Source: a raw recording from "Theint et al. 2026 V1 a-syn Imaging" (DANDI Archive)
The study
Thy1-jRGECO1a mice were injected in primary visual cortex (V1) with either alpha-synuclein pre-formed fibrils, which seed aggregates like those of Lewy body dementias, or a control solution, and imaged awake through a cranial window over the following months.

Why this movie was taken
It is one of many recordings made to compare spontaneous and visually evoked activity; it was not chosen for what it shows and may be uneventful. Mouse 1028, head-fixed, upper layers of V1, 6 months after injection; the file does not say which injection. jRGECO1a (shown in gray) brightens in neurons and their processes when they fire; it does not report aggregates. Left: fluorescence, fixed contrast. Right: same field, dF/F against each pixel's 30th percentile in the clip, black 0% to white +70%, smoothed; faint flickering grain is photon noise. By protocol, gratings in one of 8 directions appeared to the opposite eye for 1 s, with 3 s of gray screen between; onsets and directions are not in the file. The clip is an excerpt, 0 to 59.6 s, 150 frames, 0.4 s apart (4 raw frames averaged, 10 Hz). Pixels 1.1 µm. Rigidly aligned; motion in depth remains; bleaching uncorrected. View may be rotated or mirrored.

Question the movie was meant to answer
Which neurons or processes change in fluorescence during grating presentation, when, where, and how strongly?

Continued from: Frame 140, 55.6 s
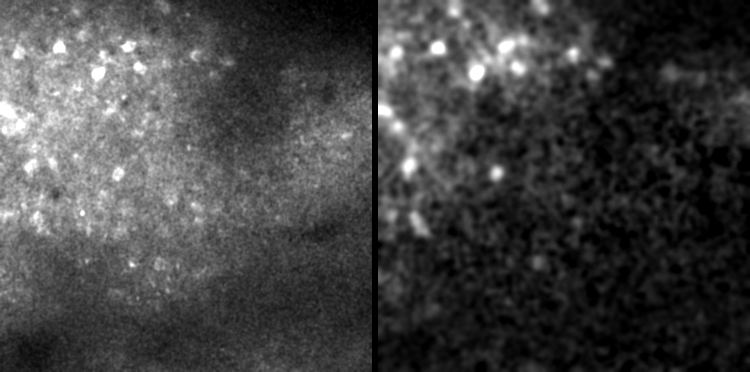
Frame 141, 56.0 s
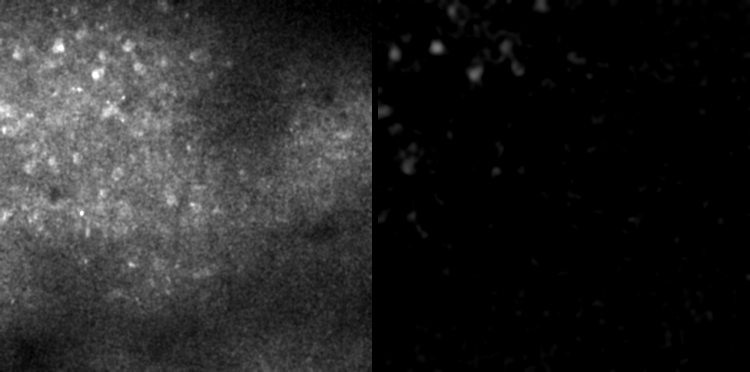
Activity in the recruited group declines but persists in place: relative to the rest of the field, two of the brightest upper cells keep most of their signal 0.4 s later, and most other members keep about a third to a half. The central structure, the elongated one near the outer edge and the streaks between spots fall further, to faint traces. By the test I set at 55.6 s, this graded, cell-by-cell decay means the group probably did fire.

The fall looks steeper than it is, because the whole field dims by 3 to 7%, including the far patch and the sparsely labelled dark bands, probably through a light-level change. Calcium clearance explains the rest, since jRGECO1a halves in about 0.1 to 0.2 s in V1 of these mice (PMC6181368). The brightest cells have therefore probably kept firing into this sample, while others stopped earlier.

Fine resting puncta in the upper field become easier to see as the active cells dim, so their return does not by itself show that the focal plane moved. A shared burst lasting a few tenths of a second, evoked by a grating or arising internally, fits best; with the group already fading, strong drive over the full 1 s of a grating looks unlikely.

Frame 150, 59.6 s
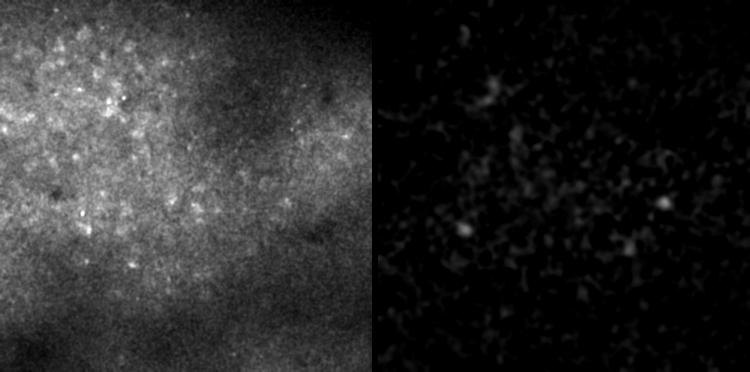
The network leaves the shared burst behind and returns to sparse, alternating firing. The recruited upper-field cells keep declining through 56.4 s and are near baseline by 56.8 s, a tapering course that fits firing followed by calcium clearance, so the shared activity lasted about a second at most. A structure beside the upper dark band is then moderately raised at 56.8 s and gone by 57.6 s, as expected of brief firing.

At 58.4 s one compact far-patch soma, the same one that fired at 48.4 s, stands out over quiet neuropil. It is weaker at 58.8 s and near baseline by 59.2 s, so a single-cell burst is plausible.

By 59.6 s a low main-field structure and two below the far patch rise, while the background remains within 1% of its local baseline. The upper-field puncta keep close to their usual pattern, so firing of a few cells is more likely than a depth shift. The central soma that had usually fired near multiples of 4 s gives little response around 56 s. Without later frames or grating onsets, the last rises cannot be tied to a stimulus.

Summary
Upper-layer V1 neurons receive visual, recurrent and arousal-related input. When they fire, calcium entry brightens jRGECO1a, which in V1 of these mice halves in about 0.1 to 0.2 s (PMC6181368). Over 59.6 s the network was mostly sparse: single cells took turns over quiet neuropil. Most strong responders were 9 to 15 µm wide, several with dim centres, fitting cell bodies. The structure beside the lower dark band fired irregularly throughout, most in the first 18 s. A central soma rose near most multiples of 4 s.

Many cells stood out together at 5.6 to 6.8, 32.0 to 32.4, 40.0 to 41.2 and, most strongly, 55.6 s; smaller groups came at 14.4, 26.4 and 36.8 s. The 55.6 s group faded in place by 56.8 s, as firing cells should. The resting pattern was displaced from 40.0 to 42.0 s, so depth movement probably shaped that episode, but not detectably at 22.0 s. Dips such as 32.8, 38.8 and 56.4 s, and much of the 22.0 s rise, affected dark bands and labelled mesh alike, so light level or slight movement, not network state, probably dominates them. Fluorescence fell by 15 to 20% over the clip, so bleaching inflates early dF/F.

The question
This movie answers partly. Although onsets are not in the file, the 4 s protocol leaves a signature. The central soma rose by about 20 to 65% in 12 of 15 cycles, starting near multiples of 4 s and lasting up to about 1.2 s, which fits grating drive. In all, 13 of 150 structures followed the 4 s period, against 1 or 2 expected by chance; the same test found none of 162 in a black-screen recording of this mouse and 69 of 258 in another grating recording. Whole-field brightness did not follow it. Most strong events, including those of the lower-band structure, did not keep that rhythm reliably and are probably spontaneous or rarely driven. Several cells exceeded the +70% display limit. Onset times, directions and more trials are needed for latency, to separate onset from offset responses, and for tuning.

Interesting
1. The central soma answered most cycles despite the changing directions, yet gave little near 32, 44 and 56 s. It may be broadly tuned and fail on certain directions, or vary with arousal. Confidence in locking is high, in its cause low. Align its trace to the stimulus log and record pupil size and running.

2. About half of the upper main-field cells in the 55.6 s burst were also active at 32.0 to 32.4 s, suggesting a recurring local ensemble with shared input. Confidence in the recurrence is moderate; that gratings trigger it, low. Test whether the group recurs for one direction, and map its receptive fields.

3. Three neighbouring soma-sized structures low in the main field became active over 40.4 to 40.8 s, while the plane was displaced. They could be separate cells sharing input, or cells brought into focus during an arousal-related movement. Confidence that they were firing is moderate. Record locomotion and a calcium-insensitive fluorophore, and find them in a high-resolution stack.

